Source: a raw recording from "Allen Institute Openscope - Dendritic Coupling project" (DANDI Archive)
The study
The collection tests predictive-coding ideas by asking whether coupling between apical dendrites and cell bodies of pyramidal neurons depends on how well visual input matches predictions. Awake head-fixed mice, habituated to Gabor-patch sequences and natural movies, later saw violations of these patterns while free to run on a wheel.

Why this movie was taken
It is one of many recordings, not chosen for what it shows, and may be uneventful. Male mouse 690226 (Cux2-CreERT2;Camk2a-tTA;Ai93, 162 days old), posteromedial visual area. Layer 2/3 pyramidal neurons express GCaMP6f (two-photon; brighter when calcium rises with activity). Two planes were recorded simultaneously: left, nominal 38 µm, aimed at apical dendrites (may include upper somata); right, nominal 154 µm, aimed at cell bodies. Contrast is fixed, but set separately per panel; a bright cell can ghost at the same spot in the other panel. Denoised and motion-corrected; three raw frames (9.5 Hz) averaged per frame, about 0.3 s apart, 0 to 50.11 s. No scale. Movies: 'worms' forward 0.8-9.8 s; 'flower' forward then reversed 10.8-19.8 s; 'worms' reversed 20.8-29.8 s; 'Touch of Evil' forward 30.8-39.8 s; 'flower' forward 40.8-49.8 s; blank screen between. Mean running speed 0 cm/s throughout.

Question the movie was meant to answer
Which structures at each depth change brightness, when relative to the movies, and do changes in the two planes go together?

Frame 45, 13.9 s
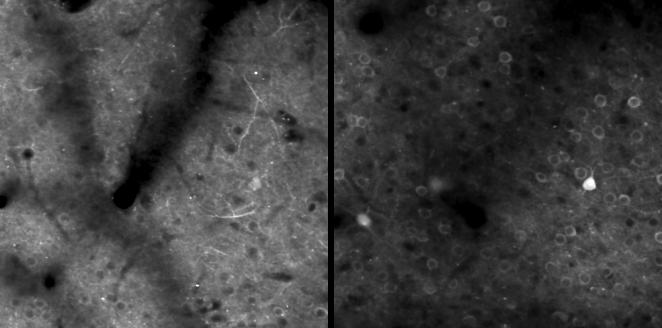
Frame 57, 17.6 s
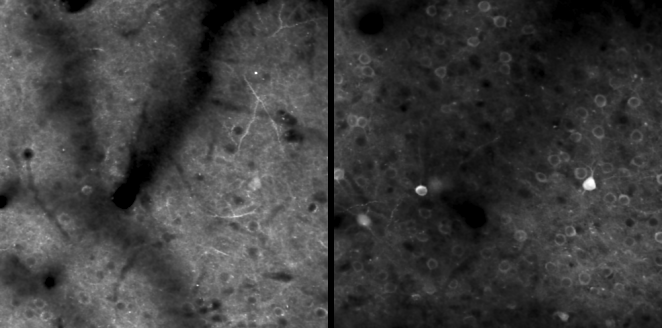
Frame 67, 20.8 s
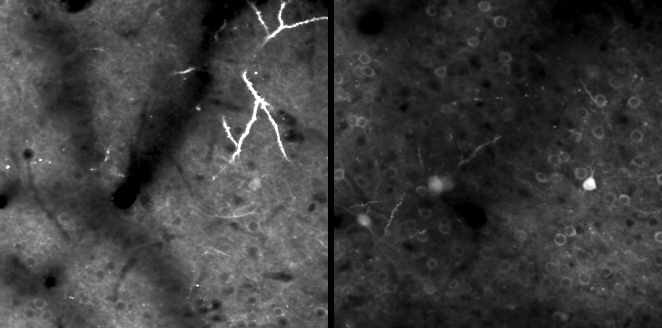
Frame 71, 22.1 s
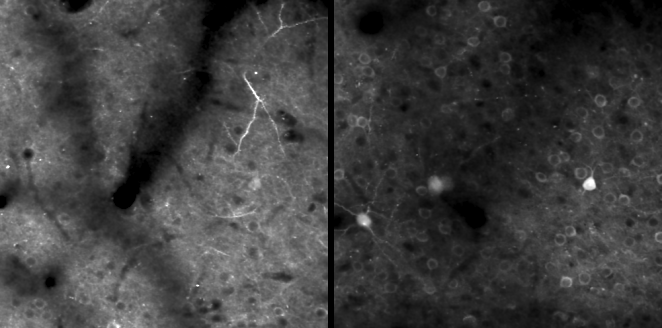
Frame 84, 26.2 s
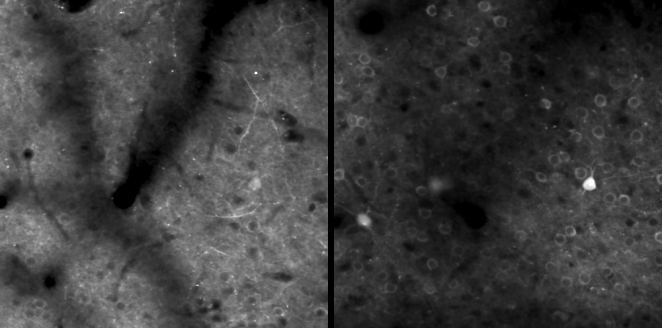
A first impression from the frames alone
A shallow arbor repeats its slow calcium event about four seconds into both 'flower' passes while the fork stays quiet. These dendrites rise from about 13.5 s and 43.5 s, peak near 15 s and 45 s, and were quiet in between. The fork is near baseline both times, so layer 1 as a whole was not excited. A tuft response to particular movie content is plausible, perhaps carried by visual or feedback input. This is the clearest repeat in the movie, but it rests on two passes.

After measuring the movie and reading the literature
One dendritic tree lights at one movie moment
In one resting mouse, a wide dendritic tree near the brain surface lit up twice in 50 seconds, both times about four seconds into the 'flower' clip, while the brightest neighbouring dendrite stayed quiet; two showings are too few to say why.

What is missing comes first. Two passes exist here, both beginning forward, with no eye data, no identified soma and no recorded reversal time. Nothing below can therefore separate image content from time within the clip, or feedback from bottom-up drive.

What is seen is clear. In the shallow plane, dendrites crossing the large vessel brighten in 2 of 2 'flower' passes and 0 of 3 other clips. The curved branch rises by 66% and 62%, peaking 4.33 and 4.27 s after onset, and stays below 7% in the other clips. The whole arbor's only peaks above 4 MAD are at 15.1, 44.1 and 45.1 s. Masks from one pass find the event in the other. The timing is good to one averaged frame, 0.32 s; rise times differ by up to 0.8 s. The picture moves at most 0.1 px. Averaging and denoising could blur onsets but not create a tree-shaped event twice. The fork is flat in both windows, though it fires at other times in the same clips.

The pieces form one radial tree around a blurred hub, as a tuft over a trunk would; that it is one cell is inferred. The upper-right dendrite rises later and may be another.

Is it tied to the clip? Grouping pixels into units, 2 of 2 shallow units active in both flower clips match in latency, against 2 of 19 in pairs of different clips. One is this arbor, the other a lower-left dendrite at 5.9 s. Both had been seen before the test. The deep plane does not support it: 1 of 6 units match, as chance predicts. My earlier tile counts overstated the case because one arbor fills many tiles, and the apparent repeat in the same mouse's AM recording did not survive unit counting. In the same field under Gabors the arbor shows nothing, a weak negative. I put clip-locking at about 70% for this arbor only.

The lower-left dendrite cautions against a pure content reading: if the first clip reverses at midpoint, it repeats after the images diverge. No deep soma follows the arbor; the best candidate fires when it is silent.

The record reports no such result and no paper on the dataset was found. The nearest known work is PMC10619982: nearly all AM-PM units have movie-fields, even in immobile mice. Tuft-wide events are known in layer 5 (PMC6974354). What is left as new is one layer 2/3 tuft in PM, twice. The remaining 37,462 raw frames could settle it.

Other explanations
1. Chance match of two spontaneous events, about 15%. An unselected match within 0.3 s is about 1% at this event rate (my estimate), raised by choosing after viewing among 45-58 units.
2. State, eye movement or pupil change triggered by the clip, about 10%. Running is zero; eye data absent. Fork quiet.
3. Elapsed time since any clip onset, about 3%: nothing at this latency in 3 of 3 other clips. Elapsed time within 'flower' is not separable from content.
4. Motion, focus, denoising or averaging, under 1%: shifts at most 0.1 px. Averaging three frames and denoising can blur onset times but could not place a tree-shaped event in two windows 30 s apart.
5. Ghost from the deep plane, under 2%: no matching tree there; below the hub only small bumps at 9.5, 32.8 and 40.3 s.
6. Several cells firing together rather than one arbor: not excluded, and compatible with clip-locking.

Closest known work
NEAREST: PMC10619982 (opened, passages): 97% of AM-PM units are tuned to segments of a repeated movie ('movie-fields'), also in immobile mice. Same: area, repeatable movie moments. Differs: extracellular spikes, not dendrites.
PMC8397750 (opened, passages): V1 neurons respond to repeated clips with sparse episodes precise in time. Differs: V1, not described as dendritic.
PMC6974354 (opened, passages): widespread correlated events throughout single layer 5 tufts in V1. Differs: layer 5, gratings and darkness.
PMC10244179 (opened, passages): visual stimuli evoke global and local events in layer 5 tufts; feedback facilitates them. Differs: V1, layer 5.
PMC10860604, PMC10192216 (opened, passages): same group, dendrites and somata, Gabor and visual flow; no movie-locked arbor in the passages read.
Left as new: only that one layer 2/3 tuft in PM does this, in two passes.

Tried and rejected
Tile counts as evidence: withdrawn as independent evidence, since tiles of one arbor are counted repeatedly and some unshared pairs also exceed their null (other2 'Touch of Evil' first half 7 vs max 3; other6 deep 'worms' second half 11 vs max 7; other3 'flower' first half 4 vs max 2).
Unit count in a check: failed its positive control (arbor missed); replaced by a check.
Repeat in the AM movie: not upheld.
Frame correlation for the flower pair: 0.257 in the first half against 0.032 (SD 0.039, max 0.095) off the diagonal, but 'worms' reversed with 'flower' forward also gave 0.233 in its first half, from the fork at clip onset; so this measure alone does not show content. Its mirror value, 0.105, is just above the off-diagonal maximum and uninformative.
Owning soma: best deep candidate at (95,10) also fires at 26.2, 36.2 and 42.9 s.
Motion and brightness: rejected.

